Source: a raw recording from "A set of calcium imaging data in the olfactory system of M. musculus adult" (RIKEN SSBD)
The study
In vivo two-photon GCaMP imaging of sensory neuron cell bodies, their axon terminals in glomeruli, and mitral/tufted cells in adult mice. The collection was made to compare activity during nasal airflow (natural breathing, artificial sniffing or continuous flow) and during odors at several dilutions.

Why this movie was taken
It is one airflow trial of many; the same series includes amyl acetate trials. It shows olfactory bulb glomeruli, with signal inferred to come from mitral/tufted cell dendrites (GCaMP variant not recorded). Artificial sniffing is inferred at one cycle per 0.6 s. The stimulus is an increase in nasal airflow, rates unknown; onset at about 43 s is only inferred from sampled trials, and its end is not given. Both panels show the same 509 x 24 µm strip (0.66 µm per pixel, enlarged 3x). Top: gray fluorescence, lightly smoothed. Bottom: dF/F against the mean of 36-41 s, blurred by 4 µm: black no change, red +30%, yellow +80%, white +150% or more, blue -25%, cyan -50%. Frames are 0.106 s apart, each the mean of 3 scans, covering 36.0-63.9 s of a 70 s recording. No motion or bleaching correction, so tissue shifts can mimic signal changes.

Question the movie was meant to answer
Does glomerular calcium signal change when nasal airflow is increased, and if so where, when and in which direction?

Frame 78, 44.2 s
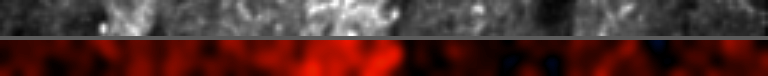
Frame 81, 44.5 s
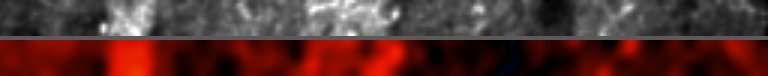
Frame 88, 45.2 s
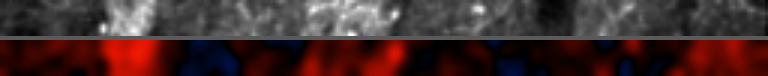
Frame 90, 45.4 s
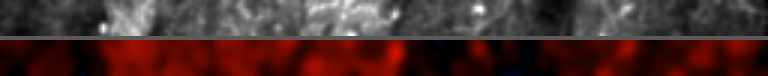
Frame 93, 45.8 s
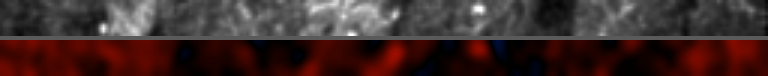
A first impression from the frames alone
Excitation turns to suppression during the step, and the step's end deepens it. This region peaks near 25% up at 44.3 s, crosses reference near 47 s, sits roughly 10% down by 51 s and reaches about 15-20% down after 55.5 s. The further fall at the end is of the same order as the 6-9% tonic lift reported in the adjoining neuropil. Inference: two processes add, a tonic airflow excitation and a slower suppression. Ending the excitation would unmask the full suppression, which then lasts at least 8 s. Known candidates are tonic or presynaptic GABAergic inhibition, a fall in receptor input, or calcium-dependent hyperpolarization of the tufts. Local bleaching or axial drift could contribute.

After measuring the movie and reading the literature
One glomerulus dims below baseline after airflow rises
In one airflow recording, one of seven measured regions of a mouse's olfactory bulb brightened when nasal airflow was thought to rise, faded below its starting level within about four seconds, and dimmed again about eight seconds later, when the airflow step probably ended; the same region also ended dim in one odor recording.

Needed but impossible here: trials without a step, recorded airflow, imaging of sensory terminals, inhibition block, other animals. What follows is one glomerulus in two recordings.

A glomerulus already has ongoing activity, because each sniff drives it. The question is what happens to that activity after a stronger stimulus. The first reader's description is right. The glomerulus rises about 20% (sniff average; raw peak 24%) just after airflow is thought to increase, returns to reference at 47.4 s, settles at -6 to -9%, and falls to about -17% after 56 s. The late fall is a separate event: the signal was flat to slightly rising before it, and the 10.6-point drop exceeds the largest baseline change, 2.7 points. Two other regions fall at 55.5-56 s and a third at 57.0 s, so a stimulus end near 56 s is inferred. It is the only one of seven regions with a lasting undershoot.

The dimming fills the glomerulus, stops at its borders, comes with negligible in-plane shift, and recovers between trials. Averaging and blur could not make it. Axial movement cannot be tested.

In the amyl acetate trial the same glomerulus rises 43%, declines to +2%, and drops to -15.7%. The undershoot repeats; crossing below reference during stimulation does not.

This narrows the first reader's explanation. The final drop is of the order of the neuropil lift in the airflow trial, but in the odor trial it is larger although the neuropil shows no lift. There it reflects this glomerulus's own residual drive. Two added processes fit the curves, and so does one: a gain falling by about 70% with a time constant of 2.8 s, acting on ongoing and added drive together, with constants shared by both trials. The sniff-locked ripple falls by 28-38% here and does not fall significantly in the five other regions tested. That supports a loss of ongoing sniff drive, but it is less than the 71% the model predicts, and low calcium could itself shrink the ripple. Other excited regions hardly undershoot: in the odor trial R3 rises 74% and ends at -3.6%. The gain account is a favoured description for this glomerulus, not a proven mechanism.

Published glutamate imaging ties suppression mainly to reduced excitatory drive (PMC8059884); input-output imaging places some odor adaptation in the bulb (PMC8474650). Dendritic calcium cannot separate these. Long suppression of excited glomeruli after odor offset is in print (PMC13066794), and odorless airflow is known to change mitral/tufted firing (PMC3027679). What may be new is the same course with airflow and no odor. The source paper could not be read, so even that is provisional.

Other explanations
1. First reader's form: phasic plus tonic excitation with independent slow suppression. Not excluded; equal fit with one more parameter. About 30%. For: fitted tonic term 8.3±3.6 and the 10.6-point drop are of the order of the neuropil lift (about 6%). Against the link to neuropil: in the odor trial this region drops 17.7 points while N and F have no positive lift (N -0.6 to +0.7, F -5.6 to +0.2), so there the drop follows the glomerulus's own residual drive.
2. Slow subtraction from constant excitation: disfavoured. It predicts equal steps at onset and end; seen about 20 and 10 (airflow), 43 and 18 (odor).
3. Axial drift or focus: about 5%. For: z unmonitored; pattern correlation falls to 0.97. Against: same timing in two trials, all brightness classes dim, flat neighbours. The specific ripple loss does not settle it, since a focus change could also reduce ripple.
4. Bleaching: about 2%; flat baseline, abrupt second drop, recovery between trials.
5. Blood-volume absorption: about 5%; size and sharp borders argue against, no vessel or label control.
6. Inhibition from neighbouring glomeruli (part of the circuit mechanism, not a separate share): neighbour activity differs greatly (R3 +11 vs +74%) while the final undershoot is alike, but most glomeruli lie outside this strip.
7. Spontaneous fluctuation: about 5%. It recurs at the same time and level, but n=2 and there is no unstimulated trial. The adjacent bright tuft fluctuates by up to 13% before onset, so large spontaneous swings do occur in this tissue.

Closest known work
Nearest: PMC13066794 (opened). Mouse mitral/tufted glomerular dendrites, GCaMP6f, two-photon: glomeruli excited during an odor are suppressed after it ends, for long periods. Same: compartment, sign reversal at offset, long duration. Differs: odors, no airflow step found in passages read. LEFT AS NEW: the same course in an airflow trial without odor, in one glomerulus, and its similar depth after odor in that glomerulus.
PMC8059884 (opened): glutamate and calcium in the same glomeruli; adapting and biphasic responses (biphasic 3.5% of responsive pairs); calcium suppression nearly always with reduced glutamate. Odors only.
PMC8474650 (opened): bulb output adapts to repeated odor while receptor input stays relatively stable; the opposite lead on site.
PMC4585128 (opened): 30 s odor reduces later glomerular responses, attributed to reduced peripheral input; test pulses, not baseline.
PMC3027679 (opened): deodorized airflow and its rate change mitral/tufted firing in rats; no within-step adaptation or offset undershoot in passages read.
PMC11908152 (opened): excited and suppressed mitral/tufted glomeruli by odor concentration; passages read do not concern offset.

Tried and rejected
In-plane drift: too small. Bleaching: rejected. Local reference subtraction: result survives. Pure subtraction: worse fit. Neuropil lift as necessary cause of the drop: fails in the odor trial. A general rule that excited regions undershoot: rejected. Sniff phase against R2: no lasting change (ROI 23, 16, 18 and 15, -2, 19 degrees before, during, after). Bright tuft (112-156): late -14.2% in the odor trial but its baseline swings to -12.9%, so not counted. First model fit did not converge, redone; its frame-wise errors were replaced by block bootstrap.

